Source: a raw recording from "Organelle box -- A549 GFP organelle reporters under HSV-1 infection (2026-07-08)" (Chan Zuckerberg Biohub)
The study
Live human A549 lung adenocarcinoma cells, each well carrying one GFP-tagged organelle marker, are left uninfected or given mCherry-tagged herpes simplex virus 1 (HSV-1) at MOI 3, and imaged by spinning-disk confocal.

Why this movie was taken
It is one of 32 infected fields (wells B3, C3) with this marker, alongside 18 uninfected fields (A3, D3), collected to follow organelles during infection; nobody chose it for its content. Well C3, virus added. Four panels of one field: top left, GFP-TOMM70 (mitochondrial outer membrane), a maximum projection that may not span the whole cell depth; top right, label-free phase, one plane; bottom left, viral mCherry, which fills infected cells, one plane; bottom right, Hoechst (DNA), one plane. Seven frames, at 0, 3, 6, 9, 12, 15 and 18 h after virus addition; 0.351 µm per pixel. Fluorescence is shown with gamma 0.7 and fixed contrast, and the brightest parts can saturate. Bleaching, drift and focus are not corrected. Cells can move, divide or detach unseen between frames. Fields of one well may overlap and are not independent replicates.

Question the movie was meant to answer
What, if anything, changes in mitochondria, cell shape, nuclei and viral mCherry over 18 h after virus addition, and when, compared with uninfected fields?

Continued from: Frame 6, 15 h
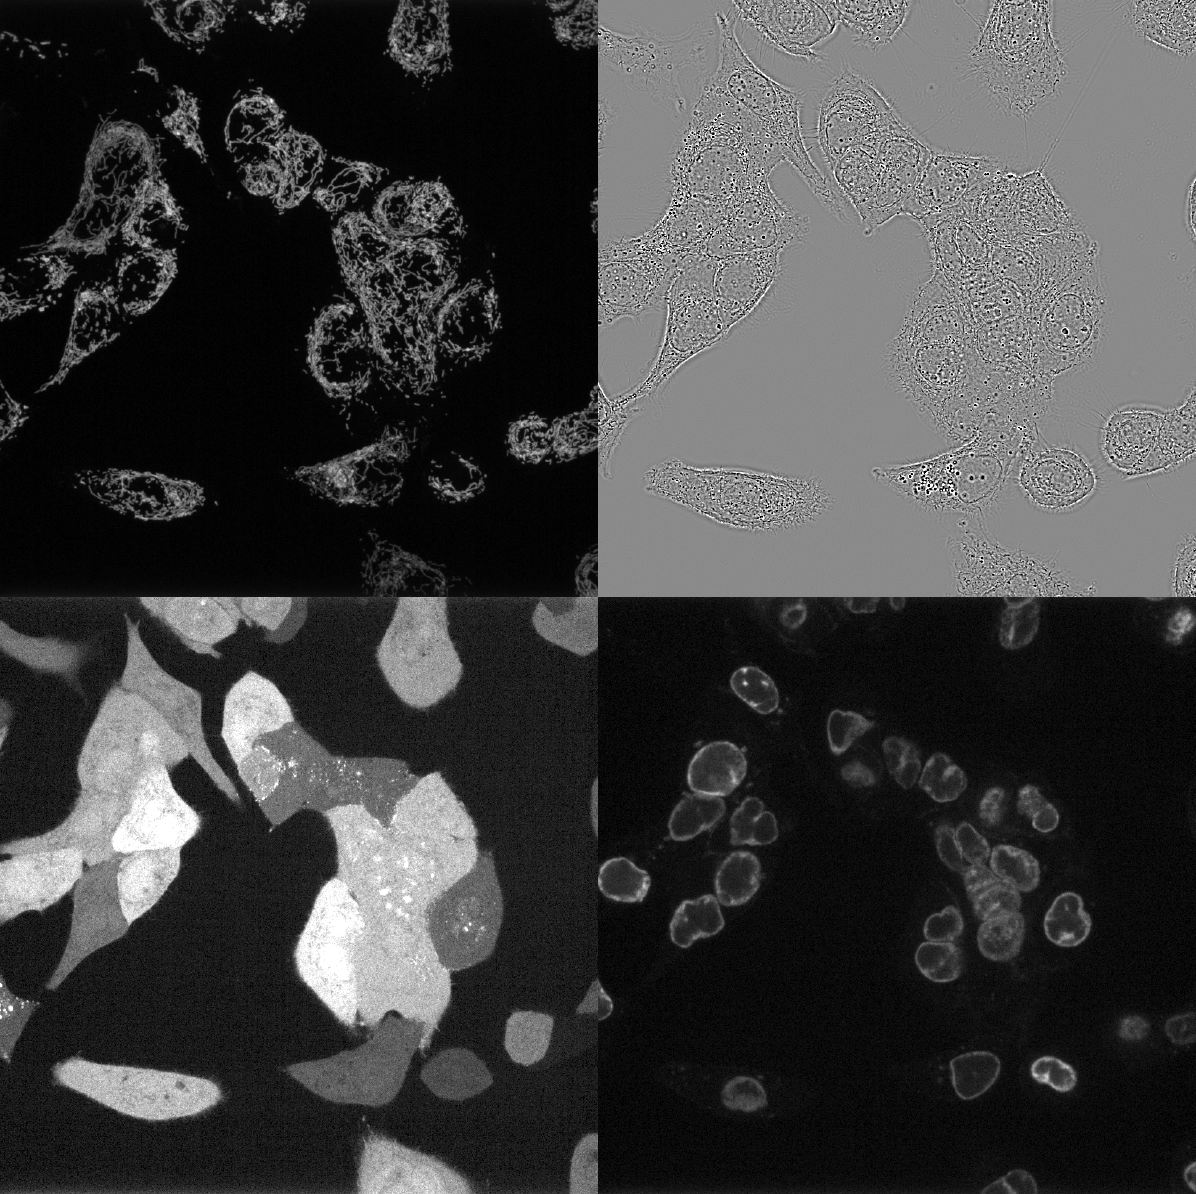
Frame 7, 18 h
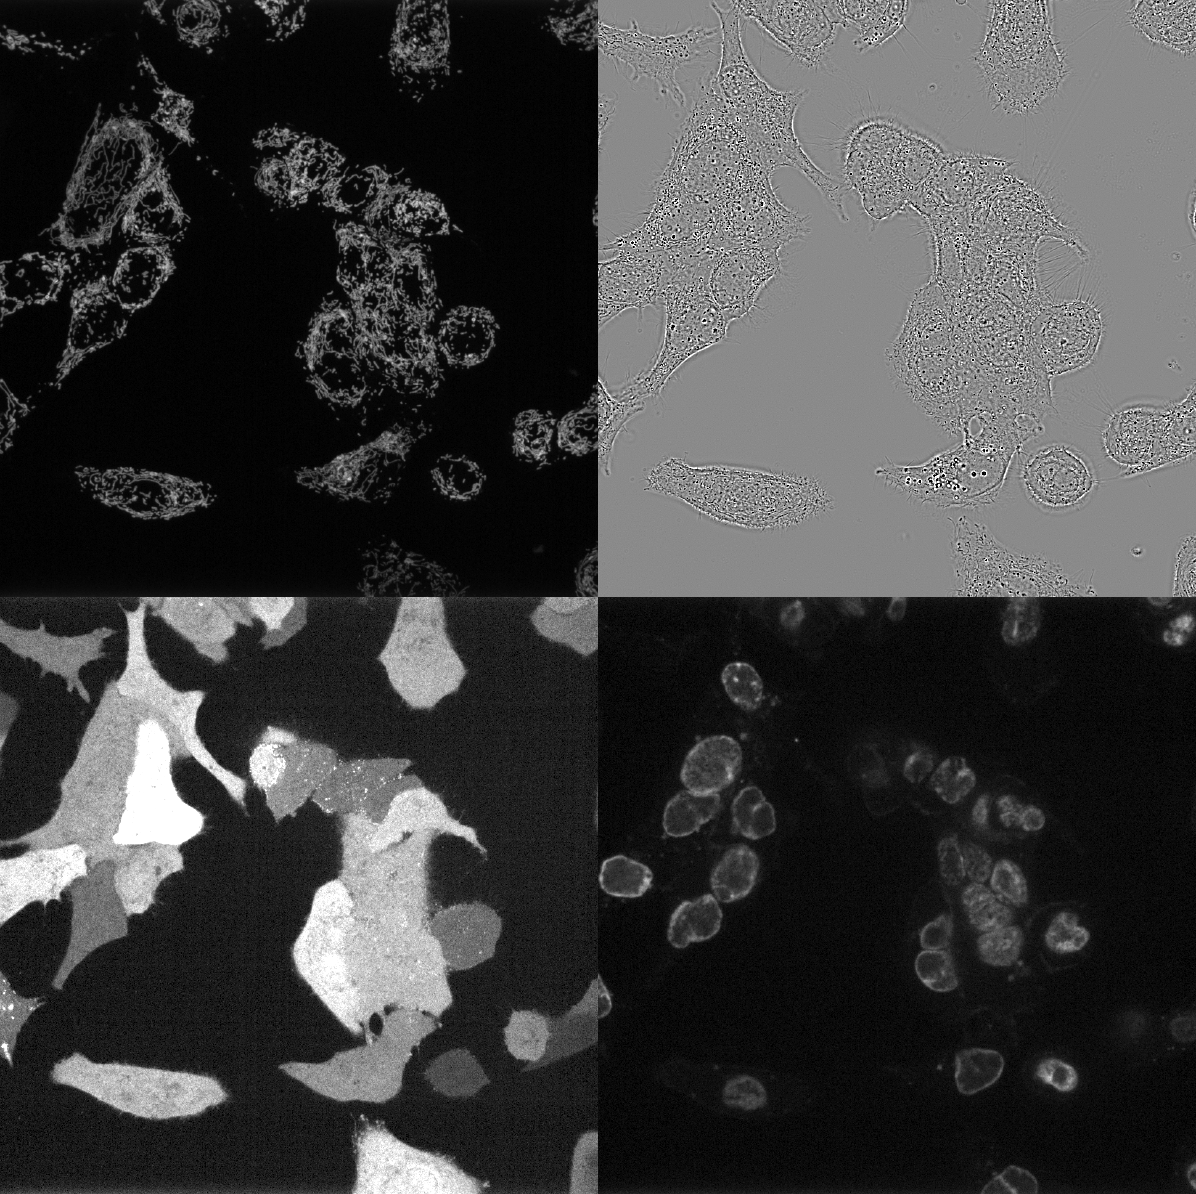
Late infection is now changing cell shape more than it raises viral protein. Several cells lose their spread form, probably because infection weakens adhesion and remodels actin. The dim cell beside the central mass has contracted into a compact disc, leaving retraction fibres and a ring of mitochondria around its nucleus. The bright cell at the upper end of that island has withdrawn into a dome, and its nucleus has nearly left the focal plane. mCherry rises clearly in the long-tailed and vesicle-rich cells but is level or lower in the spindle cell, much of the mass and the shrunken left-island cell, so accumulation has become uneven.

The upper neighbour now arches over the top of the mass, brighter than it and behind a sharp mCherry border, which argues that the two never freely mixed cytoplasm. The large puncta have mostly gone from the mass, but a lower focal plane could explain that.

Mitochondria have shortened further and look dotted in the compact disc and parts of the mass, yet stay filamentous in the large left-island cell. The field's average connected stretch is back near 11 µm, about half its 6 h peak and close to the uninfected level. Earlier work places mitochondrial fragmentation and falling ATP late in HSV-1 infection (PMC11045090). Cells still cover only about 55% of the field, while uninfected cells have grown to near confluence. Over 18 h the networks therefore lengthened and then shortened, alongside viral expression and nuclear remodelling, without complete collapse.

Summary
HSV-1 uses the host nucleus to express and copy its genome, and here infection progressed unevenly through A549 islands. At 0 and 3 h, cells were mCherry-negative with textured nuclei, but mitochondrial networks were already lengthening by 3 h. By 6 h, a few cells expressed mCherry, the networks were at their longest and the islands had retracted, including around negative cells. By 9 h, expression had spread, and a central group shared nearly even mCherry across about six nuclei, probably a syncytium made by viral fusion proteins; its left lobe and upper neighbour later proved distinct. Expression was nearly general by 12 h, rose in most cells to 15 h and in only some after that. From 6 h onward, more nuclei showed a Hoechst rim around a dim interior, as expected if replication compartments push chromatin outward. Mitochondria shortened in the brightest left-island cell and the spindle cell by 9 h, then in the central mass and the dim cell beside it by 12 to 18 h, while the large left-island cell kept long filaments. Several cells contracted, and one left-island cell shrank by about a third from 6 to 12 h without recovering.

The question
This movie, set beside three uninfected fields and two other infected ones, largely answers the question. Viral mCherry is absent at 0 and 3 h, present in a few cells at 6 h, widespread by 9 to 12 h and nearly level across the field from 15 to 18 h; uninfected fields stay at background. Nuclear rims appear in some cells at 6 h and in many by 9 to 15 h, and are rare in uninfected fields, although single-plane focus makes individual nuclei unreliable. Cell cover fell from about 70% to 54% by 9 h and stayed near 55%, while uninfected cells spread to 95% or more, so loss of spread is associated with virus; single rounded cells are less telling, because uninfected fields also contain them. Mitochondria changed in two phases: the average connected stretch rose from about 12 to 21 µm by 6 h, then fell to about 11 µm by 18 h. Both other infected fields did the same, while uninfected fields stayed near 10 to 13 µm, so focus or bleaching alone is unlikely. The late value only returns to the uninfected level on average, and there was no complete collapse. Fields from one well are not independent, and the reporter does not show which viral step is responsible.

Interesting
1. Mitochondria lengthened before mCherry was visible and shortened after it. Infection-induced elongation and late fragmentation are both described for HSV-1 (PMC11045090, PMC8609356), but retraction or a stress response could also contribute. I am fairly confident of the two phases and unsure of the cause; inactivated virus, a viral polymerase inhibitor and DRP1 staining would test it.

2. Nuclear rims can precede strong mCherry: several left-island nuclei were rimmed at 9 h while reporter was weak, and the lower vesicle-rich cell had a rimmed nucleus with weak mCherry at 12 h. The reporter may lag viral DNA replication. I am moderately sure; z-stacks, ICP8 staining and a viral polymerase inhibitor would test it.

3. The central mass probably fused, because a region that was mCherry-negative at 6 h matched it by 9 h, while several bordering cells kept sharp mCherry steps to 18 h. Fusion may depend on glycoprotein levels, junctions or infection timing. Matching brightness alone misled twice, at the left lobe and the upper neighbour. Mixing differently labelled cells, membrane dye and blocking gB or gH would test it.

4. mCherry puncta were faint in the mass by 6 h, enlarged by 15 h and mostly absent there at 18 h, while smaller puncta remained in dimmer cells above. They could be aggregates or endolysosomes being cleared, or simply out of plane. Confidence in their identity is low; LAMP1 labelling and frequent z-stacks would help.

